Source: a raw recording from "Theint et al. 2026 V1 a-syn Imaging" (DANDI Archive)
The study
Lewy body dementias involve alpha-synuclein aggregates in cortical neurons and impaired visual perception. The authors inject primary visual cortex (V1) of Thy1-jRGECO1a mice with alpha-synuclein pre-formed fibrils, which seed aggregates, or a control solution, then image the awake mice through a cranial window over the following months.

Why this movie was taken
It is one of many recordings of spontaneous and visually evoked activity. This one is spontaneous: an awake, head-fixed mouse before a black screen, 3 months after injection; whether it received fibrils or control is not stated. Two-photon imaging, upper layers of V1. jRGECO1a, a red calcium indicator, brightens when neurons and their processes fire; it does not report aggregates. Left: fluorescence. Right: rise above baseline (dF/F against each pixel's 30th percentile in this clip), black 0% to white +60%; faint flickering grain is photon noise. It is a 59.6 s excerpt of a longer recording, 150 frames 0.4 s apart, each averaging four raw frames, so fast events are blurred. Pixels 1.1 µm. Frames were rigidly aligned; motion in depth remains and bleaching is uncorrected. The clip was not chosen for its content and may be uneventful.

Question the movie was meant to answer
What spontaneous activity do neurons in this V1 field show, where and when, without a visual stimulus?

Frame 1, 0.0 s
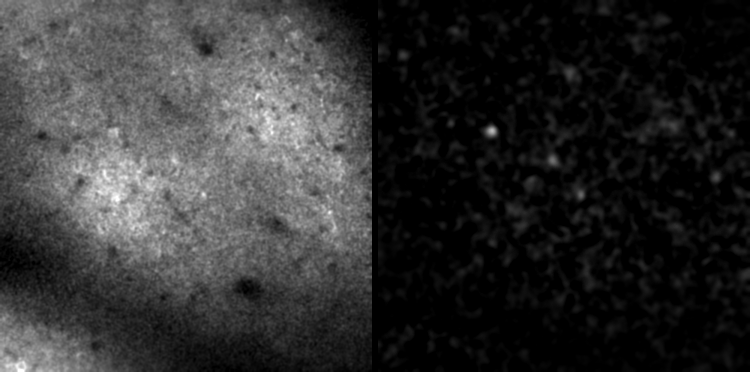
This is the upper-layer circuit of mouse V1, where pyramidal neurons, mostly excitatory, carry jRGECO1a under the Thy1 promoter. Their dendrites and axons interweave into neuropil, which gives the diffuse, grainy fluorescence filling most of the field; few cell bodies stand out. The small dark gaps are probably capillaries seen end-on or unlabelled cells, and the broad dark band crossing one corner is probably the shadow of an overlying surface vessel.

When a neuron spikes, calcium enters through voltage-gated channels and jRGECO1a brightens within tens of milliseconds, then dims as calcium is pumped out; in V1 cells of other Thy1-jRGECO1a mice the signal halved in about 0.11–0.18 s (PMC6181368). Each 0.4 s frame therefore reports a burst rather than single spikes. A cell that stops firing can go nearly dark within a frame, and one that stays bright for several has probably kept spiking. With only a black screen, activity should come mainly from recurrent cortical input, thalamus and arousal or movement signals, although in darkness excitatory V1 neurons responded little to running (PMC5030095). In other work, alpha-synuclein aggregates can alter such activity, but this mouse's treatment is unknown.

At the start the network is mostly quiet. One compact structure is clearly active, about 40% above baseline and coinciding with a bright spot in the fluorescence, so it is probably a small soma or a thick dendrite cut across. A few other spots are weakly raised, perhaps decaying from earlier firing. The neuropil shows no widespread rise, which argues against a population-wide event now.

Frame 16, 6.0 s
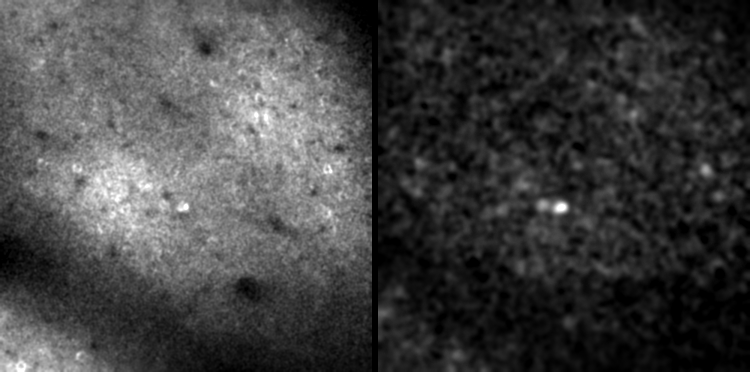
Individual neurons fire brief bursts at different times against a mostly quiet network, and a broader rise then begins. The structure active at the start has returned to baseline by 0.8 s, when a few sites at the opposite side of the field are raised instead. At 2.0 s another compact site brightens far from them, then 3.2 s is nearly silent. This fits sparse, largely asynchronous firing, which is typical of upper-layer pyramidal cells in other work.

At 5.2 s a ring-shaped soma beyond the vessel shadow fires strongly and then fades over the next two frames with its ring still in view, as a burst followed by calcium clearance would. From 5.6 s a central soma is strongly active, and at 6.0 s a weaker neighbour about 20 µm away joins it; they may share input, or the timing may be chance. Several small rings stand out, as expected for somata whose indicator is kept out of the nucleus, so the field holds more cell bodies than the first frame suggested.

The neuropil is also raised from 5.2 s, by roughly 5–10% in every part of the field, perhaps from shared input or arousal. A small shift in depth is a rival, but would less readily explain the strong, local rises.

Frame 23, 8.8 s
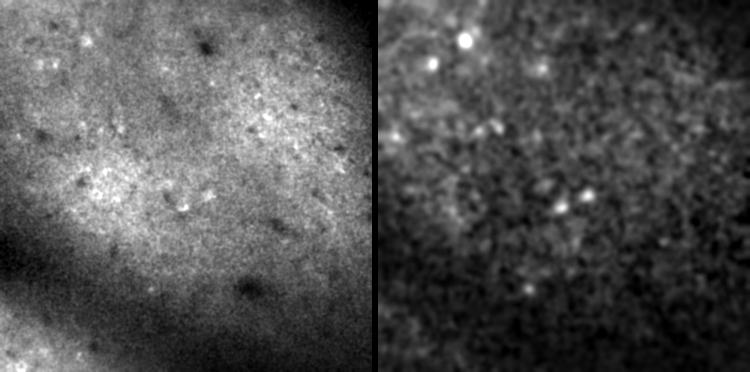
The network shifts from scattered firing by single neurons to the strongest coordinated rise so far. The soma that was strongly active at 6.0 s stays above baseline in every frame, dipping from 7.6 s and strengthening again at 8.8 s. Calcium from a single burst should have cleared within a frame or two, so it probably kept spiking, and not all bursts here are brief. Its weak neighbour has faded by 6.4–6.8 s while others nearby light up in turn, which gives little sign of a fixed, co-active pair.

Elsewhere a second soma is already raised by about 40% at 7.2 s, holds that level to 8.0 s and becomes strong at 8.4 s and strongest at 8.8 s. Then, within one frame, a cell about 45 µm from it and several other sites join in, one of them close to the first soma. The surrounding neuropil rises across the whole field, by about 15–18% around the second soma and 9–11% on the opposite side. Shared input to local dendrites and axons, perhaps tied to arousal or movement, would explain this. A tilt or shift in depth could contribute to the broad rise, but the pattern of quiet structures hardly changes across it, and it would not easily explain the soma's earlier, gradual build-up.

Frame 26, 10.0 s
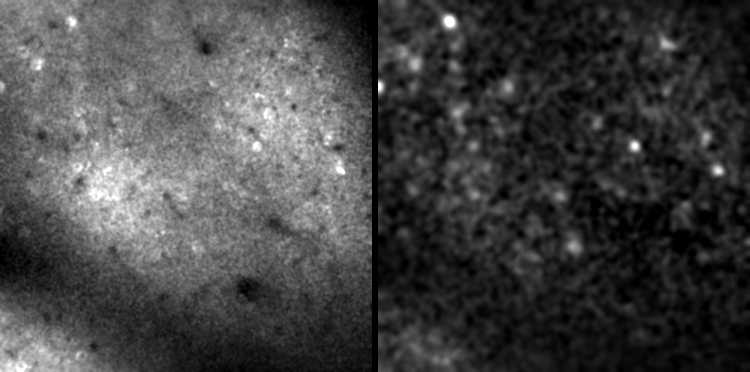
The coordinated rise subsides over about a second while a different set of neurons takes over. The neuropil falls in steps and is still raised by about 5–10% at 10.0 s. The soma that built up to 8.8 s drops to a moderate signal by 9.2 s and has nearly gone by 10.0 s; its partner about 45 µm away falls further within one frame. Both declines are within the range of calcium clearance once spiking slows, because this indicator can lose most of its signal in 0.4 s. The long-active central soma dims more gradually through 10.0 s, so it probably fired a little longer.

On the far side of the field one cell becomes strong from 9.2 s and a second, about 95 µm from it, from 9.6 s. A third, about 27 µm from the fading soma, is weakly raised from 8.8 s and strong from 9.6 s. All three remain bright at 10.0 s, probably from continued spiking.

The handover could reflect shared input reaching different neurons in turn, or only chance. The dark gaps keep their pattern and contrast, so a large shift in depth is unlikely, though a small one could add to what appears and disappears. The turnover cannot be read as activity spreading from cell to cell.

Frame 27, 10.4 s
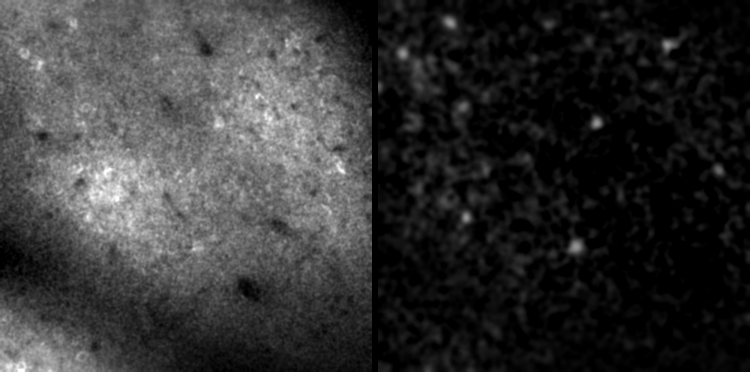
The coordinated rise ends and several neurons stop firing together. Of the pair about 95 µm apart, one cell goes from very bright to baseline within one frame. Calcium clearance could do this if its spiking ended during the previous frame, because jRGECO1a in this kind of mouse can lose most of its signal in 0.4 s; a resting cell is also hard to tell from neuropil. The other strong cells dim to about half or less but remain visible, so they probably stopped later or fired a few more spikes.

A cell about 50 µm from the vanished one has strengthened slowly since 9.2 s and is now strongest as the background falls, which makes it the best candidate for new firing. Another site farther off has held nearly the same level since 9.6 s, as continued spiking would produce.

The neuropil drops almost everywhere by a similar amount, consistent with waning shared input. Quiet cell bodies and vessel gaps keep their contrast through the drop, so loss of focus is unlikely to be the main cause, although a small shift cannot be ruled out.

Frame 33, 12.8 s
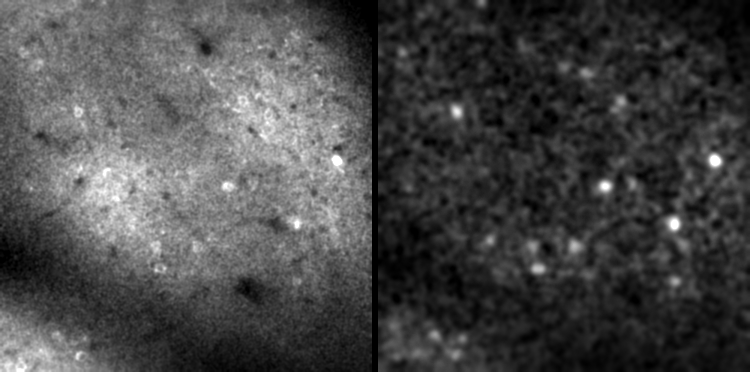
The V1 circuit goes from near silence to renewed activity, and one neuron gives the movie's clearest firing event so far. At 10.8 s almost every active site is gone and the neuropil is at or near baseline. At 11.2 s the soma across the vessel shadow, which also fired at 5.2 s, brightens alone. Its ring is visible before, during and after, so it stayed in focus. It stays bright to 12.4 s, suggesting repeated spikes rather than one, and has dimmed by about half at 12.8 s as calcium is cleared.

From 11.6 s the neuropil rises broadly and scattered cells brighten, which could reflect shared input or arousal. One central cell is bright at 11.6 s, much weaker at 12.0 s and strongest at 12.4 s in the same place; calcium clears fast enough here for two separate bursts to explain this.

By 12.8 s the rise is widespread, with a dozen sites active. New rings appear among quiet cells as well, so the tissue has probably moved slightly in depth at this point. A bright soma lies about 12 µm from an earlier active site, so it is probably a neighbour rather than the same cell still firing.

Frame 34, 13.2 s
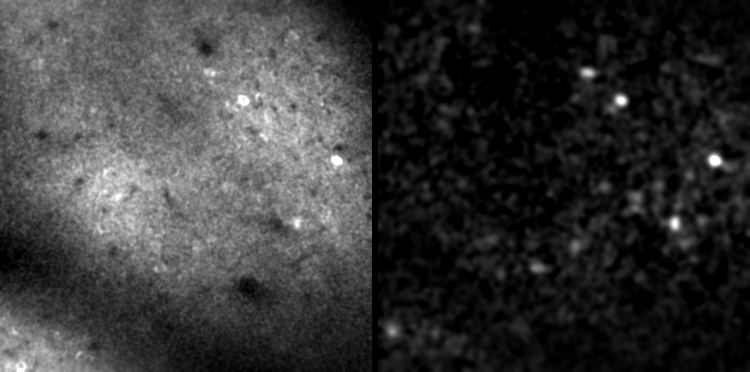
The network becomes sparse again, with one neuron starting a burst as most of the others drop out. That neuron was already visible at 12.8 s as a moderately raised ring, and by 13.2 s it is a bright, filled spot in the same place. A rise this strong in a soma already in view suggests new spiking, although a slice nearer the top or bottom of the cell could also fill in the ring. A weaker site about 50 µm away rises too, perhaps through shared input.

Two active cells on that side of the field persist at strong levels, probably by continued spiking, since calcium from a single burst would already have largely cleared.

Two other strongly active cells nearly disappear within this one frame, and the neuropil drops. Clearance after spiking stops is fast enough to explain both losses, and waning shared input would account for their timing. The pattern of quiet cells and gaps does not change further between these two frames, so another shift in depth is not needed.

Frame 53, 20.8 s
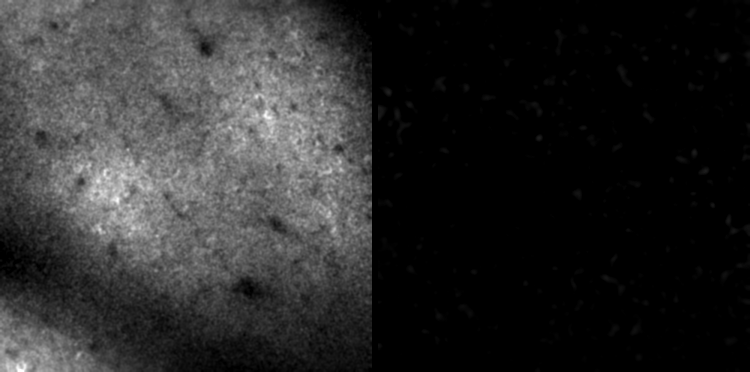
V1 neurons keep firing in turns through two broad rises, then fall to their quietest state so far. The cell that began its burst at 13.2 s drops within a frame, while its companion about 50 µm away becomes strong from 13.6 to 14.8 s, probably by repeated spiking. Until about 15–16 s the tissue sits at a slightly different depth, so focus may help some of these cells to be seen.

At 15.2 s the neuropil rises across the field and the soma across the vessel shadow is strongly active until 16.0 s. That neuron dims to a ring at 16.8 s and fires again from 19.2 to 20.0 s, when the neuropil rises a second time and several other somata join. At 20.4 s it falls from strong to near baseline in one frame with its ring still in view, which shows how quickly calcium clears here. A cell in the upper bright patch is also active near 16.0 and 20.0 s, but fires again at 17.2 s without it, so any shared drive is only partial.

Activity nearly lapses at 18.0–18.8 s. At 20.8 s no soma is clearly active and the diffuse signal is down by about 5% in every part of the field. Quiet cells and vessel-like gaps keep their contrast, so withdrawn input, or a fall in overall brightness, explains this better than defocus.

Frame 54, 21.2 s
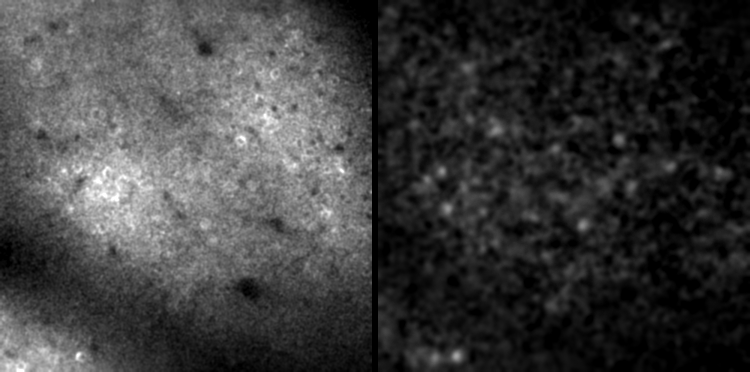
The V1 circuit wakes modestly from its quietest state. The clearest evidence is the soma across the vessel shadow: it is in view as a dim ring at 20.8 s and rises by nearly 40% at 21.2 s, so it has probably fired again. A second soma about 25 µm from it is more weakly raised, as are one near the centre and others near the bright patch on the near side of the shadow. These weaker sites could be firing, but they were indistinct at 20.8 s, so their identity is less certain.

The neuropil also rises by about 7–14% from the previous frame in every part of the field, most near the vessel shadow, as returning shared input would produce. Ring-shaped cell bodies stand out more across the field. Some of them, including one near the upper bright patch, stay close to baseline in dF/F, so becoming easier to see does not by itself mean that a cell has spiked. The contrast of quiet cells and vessel gaps differs little from 20.8 s, so refocusing is not needed to explain the rise, though a general brightness change could add to it.

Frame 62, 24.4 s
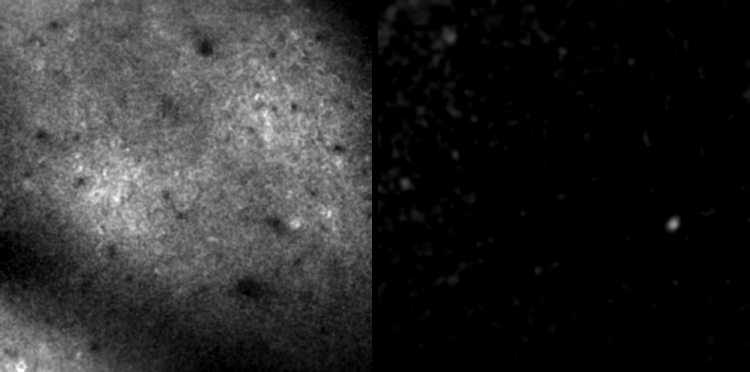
V1 neurons return to sparse firing, taking brief turns against quiet neuropil. The weak diffuse rise lasts through 21.6 s. At 22.0 s the ring-shaped soma in the upper bright patch that burst at 13.2 s fires strongly for one frame while almost everything else is quiet, and at 22.4 s it is near baseline and almost no soma is active. That one-frame event fits a brief burst and fast calcium clearance.

At 22.8 s two compact sites brighten, one within the bright patch near the vessel shadow. By 23.2 s these have faded and another soma in the upper patch becomes the strongest site, with a weaker one about 60 µm away. The strong one dims over two frames and is only faint at 24.0 s, as clearance would produce.

At 24.0 s a soma beside a vessel-like gap is strongly raised. It stays raised, though dimmer, at 24.4 s while the rest of the field falls to or below baseline, so a burst with decaying calcium is plausible. Its cell body was not evident before, which may mean a dim resting cell or one newly in focus.

The 24.4 s quiet spans the field, weakest along one edge. Quiet cells and gaps stay as distinct as before, so a loss of focus is unlikely to explain it.

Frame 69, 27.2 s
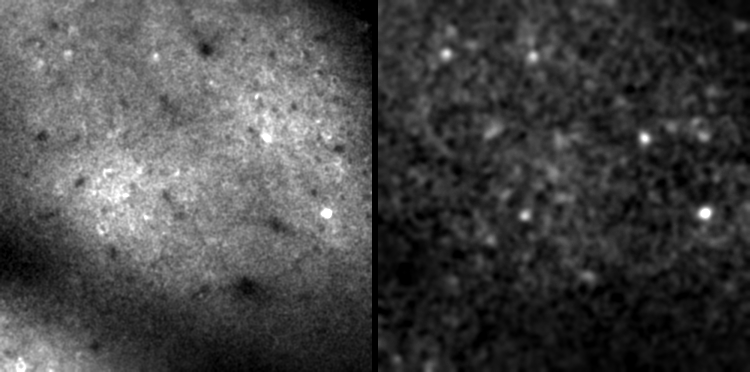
One V1 neuron gives the clearest sustained firing of this stretch, and a broader rise across the circuit then joins it. Its soma is already a faint ring near the far edge of the field at 25.2 s. By 25.6 s it is a bright, filled spot, and it stays strong in every frame to 27.2 s. Calcium clearance after one burst should have dimmed it within a frame, so it probably kept spiking. At 26.4 s it stays bright while almost everything else is at or below baseline, so shared input or a depth shift cannot easily explain its signal. The nearby soma active at 24.4 s is nearly gone by 24.8 s.

The neuropil begins to rise at 26.8 s, and by 27.2 s it is raised by about 8–12% in every part of the field and scattered somata are strongly active. One of them had fired on its own at 25.6–26.0 s and fallen quiet by 26.4 s, and another was weakly raised at 26.8 s, which suggests recruitment by shared input or arousal. Rings become more distinct in the fluorescence, which rising calcium in the cytoplasm could itself produce; the quiet structures show no clear change of depth.

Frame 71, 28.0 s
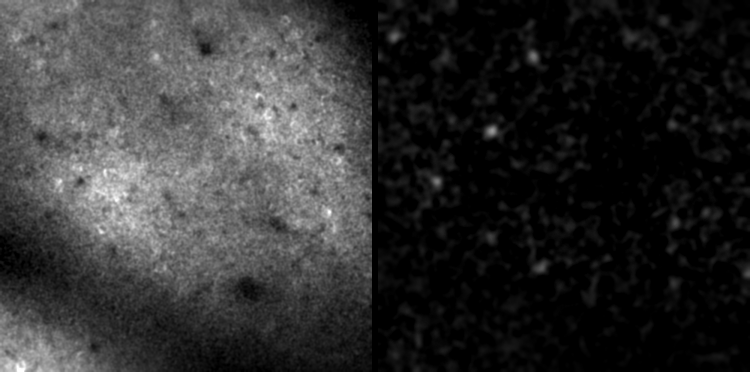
The coordinated rise ends within about 0.8 s, and the circuit returns to sparse activity. The neuron that had fired since 25.6 s probably stops spiking: its signal falls from strong to moderate at 27.6 s and to near baseline by 28.0 s, while a small bright spot persists at its site in the fluorescence. That graded fall, in a cell body that remains visible, fits calcium clearance.

The other recruited somata do not switch off together. One near the upper bright patch is almost gone by 27.6 s, as can happen when a brief burst ends and calcium clears within a frame. Two others dim over two frames, and a third stays at full strength at 27.6 s before fading, so it probably spiked a little longer. Another site sharpens from a diffuse patch into the strongest signal at 28.0 s, holding its level while the neuropil falls around it. It lies where the movie's first active structure was seen, so probably the same cell is firing again.

The neuropil drops to near or below baseline nearly everywhere, as waning shared input could produce.

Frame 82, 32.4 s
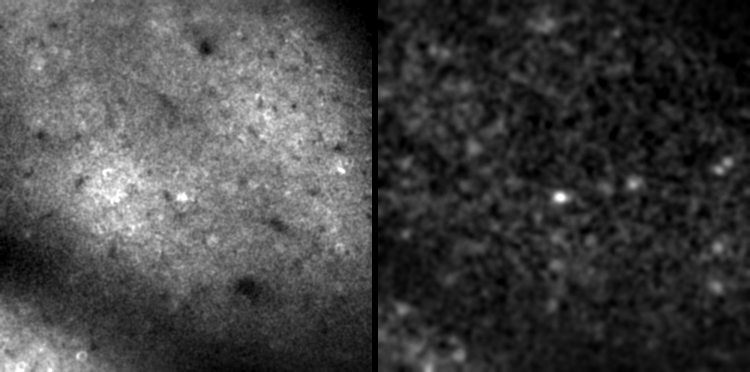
V1 stays in a lull until about 29.6 s, then recovers, and one central neuron begins sustained firing. The site strongest at 28.0 s flickers: it dims by 28.8 s, rises at 29.2 s, is gone at 29.6 s and is active again at 30.8–31.2 s. Repeated small bursts from one cell would produce this.

By 30.4 s the neuropil is raised across the field and two adjacent somata beyond the vessel shadow are active. They weaken together at 30.8 s and are still raised at 31.2 s. Shared input or arousal could drive this; the later neuropil signal is slightly stronger on their side of the field, but too weakly to say more.

The central soma is weakly raised at 30.8–31.2 s, then very bright from 31.6 to 32.4 s. Its persistence as other sites change indicates repeated spiking, although its cell body was indistinct beforehand. Another soma is strong only around 32.0 s, and a cell near the far edge is strong at 31.6 s, drops at 32.0 s and rises again, so it probably fired twice. At 32.4 s the neuropil rises again across the field, by about 6–12%, while the central soma is still active.

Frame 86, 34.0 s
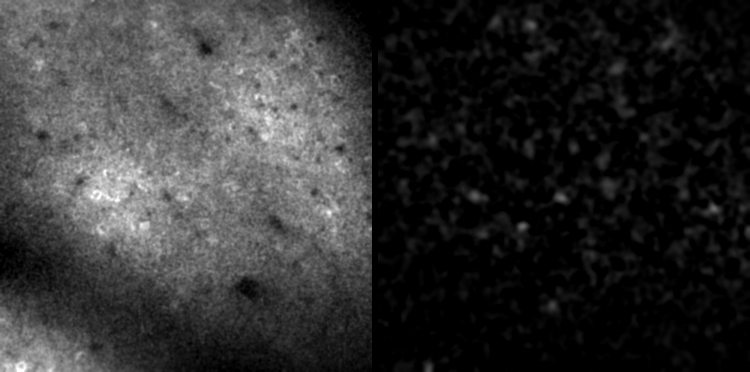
V1 neurons pass through a brief dip, a second broad rise of about 0.8 s and then a lull. The central soma bright at 32.4 s drops to a weak signal within one frame, as calcium clearance can do once spiking stops. It stays weak at 33.2 s and is slightly stronger at 33.6 s, when the neuropil around it is also raised, so any renewed firing is small.

At 33.2 s the neuropil rises by about 6–8% everywhere, and a different cell about 50 µm from the central soma and another beneath the lower bright patch become active. Both are strong again at 33.6 s, probably from continued spiking under shared input or arousal. By 34.0 s the first is near baseline while the second only dims, so it probably stopped a little later. A cell near another edge of the field is strong only at 33.6 s and leaves a weak remnant, as a brief burst would.

At 34.0 s neuropil falls to near baseline while many rings in the upper patch are distinct but not raised. Those somata are in view and apparently quiet, so at least part of this lull is a real fall in firing.

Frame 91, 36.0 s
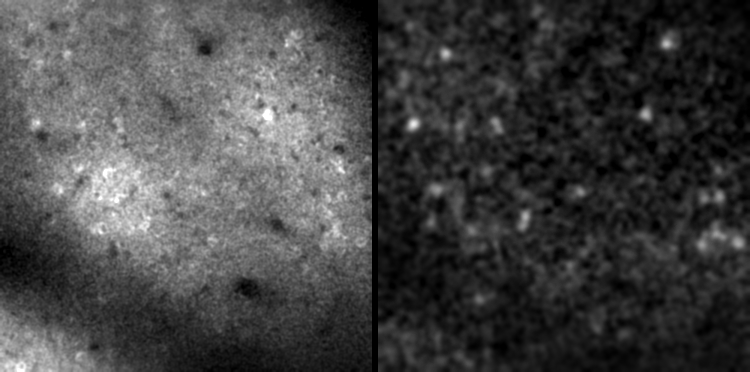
The V1 circuit emerges from the lull through one neuron, then enters a broader rise. A soma near the far edge is clearly raised at 34.4 s while nearly everything else is at baseline. It dims at 34.8 s, is strongest at 35.2 s, stays strong at 35.6 s and is only weakly raised by 36.0 s. Separate bursts followed by calcium clearance would fit. Several central sites rise at 34.8 s and fade over the next frames.

At 35.6 s the neuropil rises by about 7–12% in every part of the field, and a soma near the opposite edge brightens abruptly and stays nearly as bright at 36.0 s, which suggests continued spiking. Sites about 30–80 µm from the first neuron also rise, the nearest of them to about 40%, and by 36.0 s a compact cell in the upper bright patch joins them. Staggered recruitment by shared input or arousal could explain this. Rings become more distinct in both bright patches and along the far edge, which rising calcium could itself produce. The sequence need not be spread from the first neuron.

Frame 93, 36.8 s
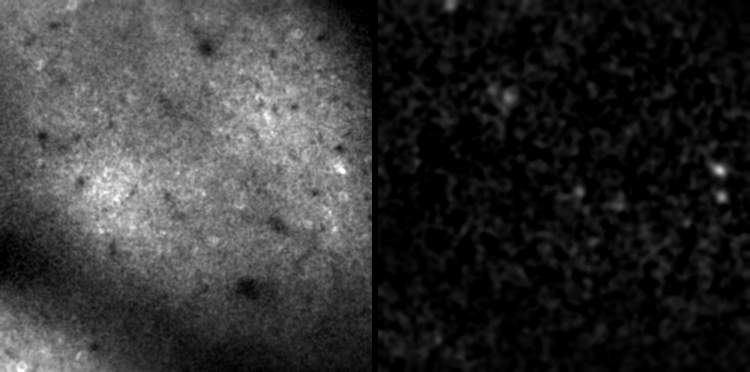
The broad rise ends within one frame, and one neuron then fires again against a quiet circuit. Two somata near the far edge, about 30 µm apart, stay raised as the neuropil falls. One of them, the neuron that led the rise, weakens at 36.0 s and strengthens again to about 45% by 36.8 s. The other holds a steady 30% or so from 36.0 s, as continued low firing would produce. Both are raised while the background is low, so shared background cannot explain them; they might share input, but one coincidence is weak evidence.

The brightest cell at 36.0 s, on the opposite side, falls to near baseline at 36.4 s, and the compact cell in the upper bright patch leaves a faint signal. Fast calcium clearance can account for both. Another site at one edge is raised only at 36.4 s.

Many rings remain in both patches at 36.4 s without raised dF/F, so these cells are in view and quiet, and waning shared input is the likelier cause of the lull. The pattern of quiet structures stays the same at 36.8 s, which gives no sign of a further shift in depth.

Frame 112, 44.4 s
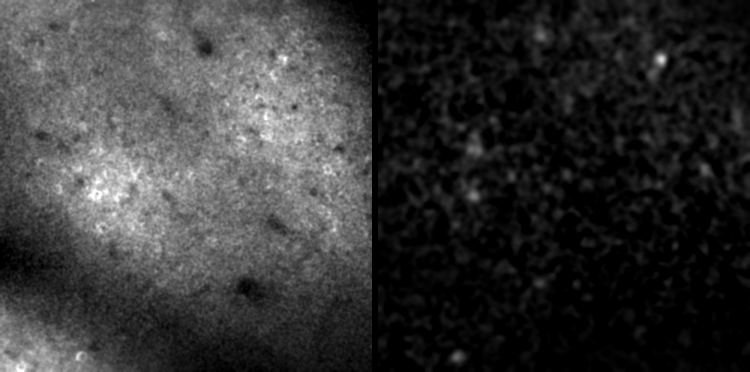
V1 neurons keep firing sparsely between broader rises near 39.6, 41.2–42.8 and 43.6–44.0 s. The soma across the vessel shadow gives the best evidence: it is raised from 42.0 s, strongest at 42.4 s, near baseline at 43.2 s, strong again at 44.0 s and fading at 44.4 s. Its ring stays visible throughout, so two bursts with calcium clearance between them fit better than defocus.

Of the pair active at 36.8 s, one cell fires at 39.2–40.0 s, peaking at 39.6 s, and its partner becomes strong at 40.0 s. They overlap again at times but also fire apart, so any shared input is loose. The soma on the opposite side that was bright at 35.6 s is active again at 39.6 s. A soma in the lower bright patch is strong from 37.6 to 38.4 s and active again at 44.0 s.

At 42.0 s several central sites within about 70 µm brighten together, and at 44.0 s a cluster of at least five somata in the lower bright patch does so, as shared input or arousal could produce. Some of these cells are clear only when raised, so focus could contribute. Between the rises, at 43.2 s, almost nothing is active. At 44.4 s the cluster fades and a cell in the upper patch is briefly the strongest.

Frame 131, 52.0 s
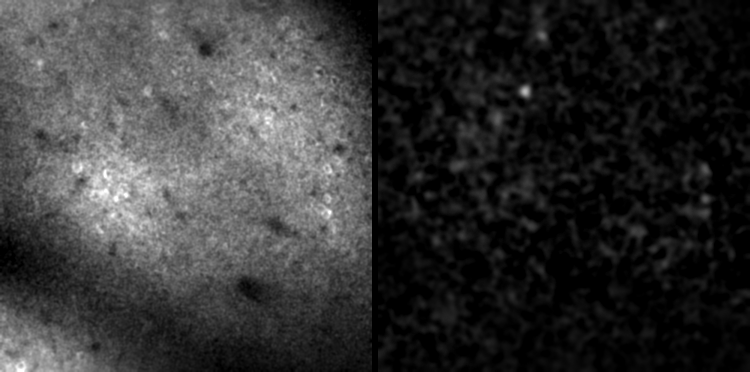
V1 neurons keep taking sparse turns, separated by lulls at 44.8–46.4 and 49.2–49.6 s and one broad rise at 46.8–47.2 s. In that rise the neuropil brightens widely, a central soma becomes very active, and another about 80 µm away near the upper bright patch joins it, as shared input or arousal could produce. The far border of the vessel shadow also brightens as a strip, however, so tissue or vessel movement may contribute. Both cells are near baseline by 47.6 s. By 48.0 s two different somata in the upper patch are weakly raised, about 40 µm apart.

At 48.8 s two other somata fire strongly, one above the lower bright patch and one near an edge. The first is still raised at 49.2 s, when the rest of the field is silent, so its signal is hard to attribute to shared background. At 49.6 s a bright ring across the shadow stays clear without raised dF/F, so defocus need not explain that lull.

Activity then returns modestly, with a small broad rise at 50.0 s. A ring-shaped soma near the far edge is raised at 50.8 s, back at baseline by 51.6 s and weakly raised at 52.0 s, so it probably fired twice. The strongest cell at 52.0 s also fired at 47.2 s, in the same place.

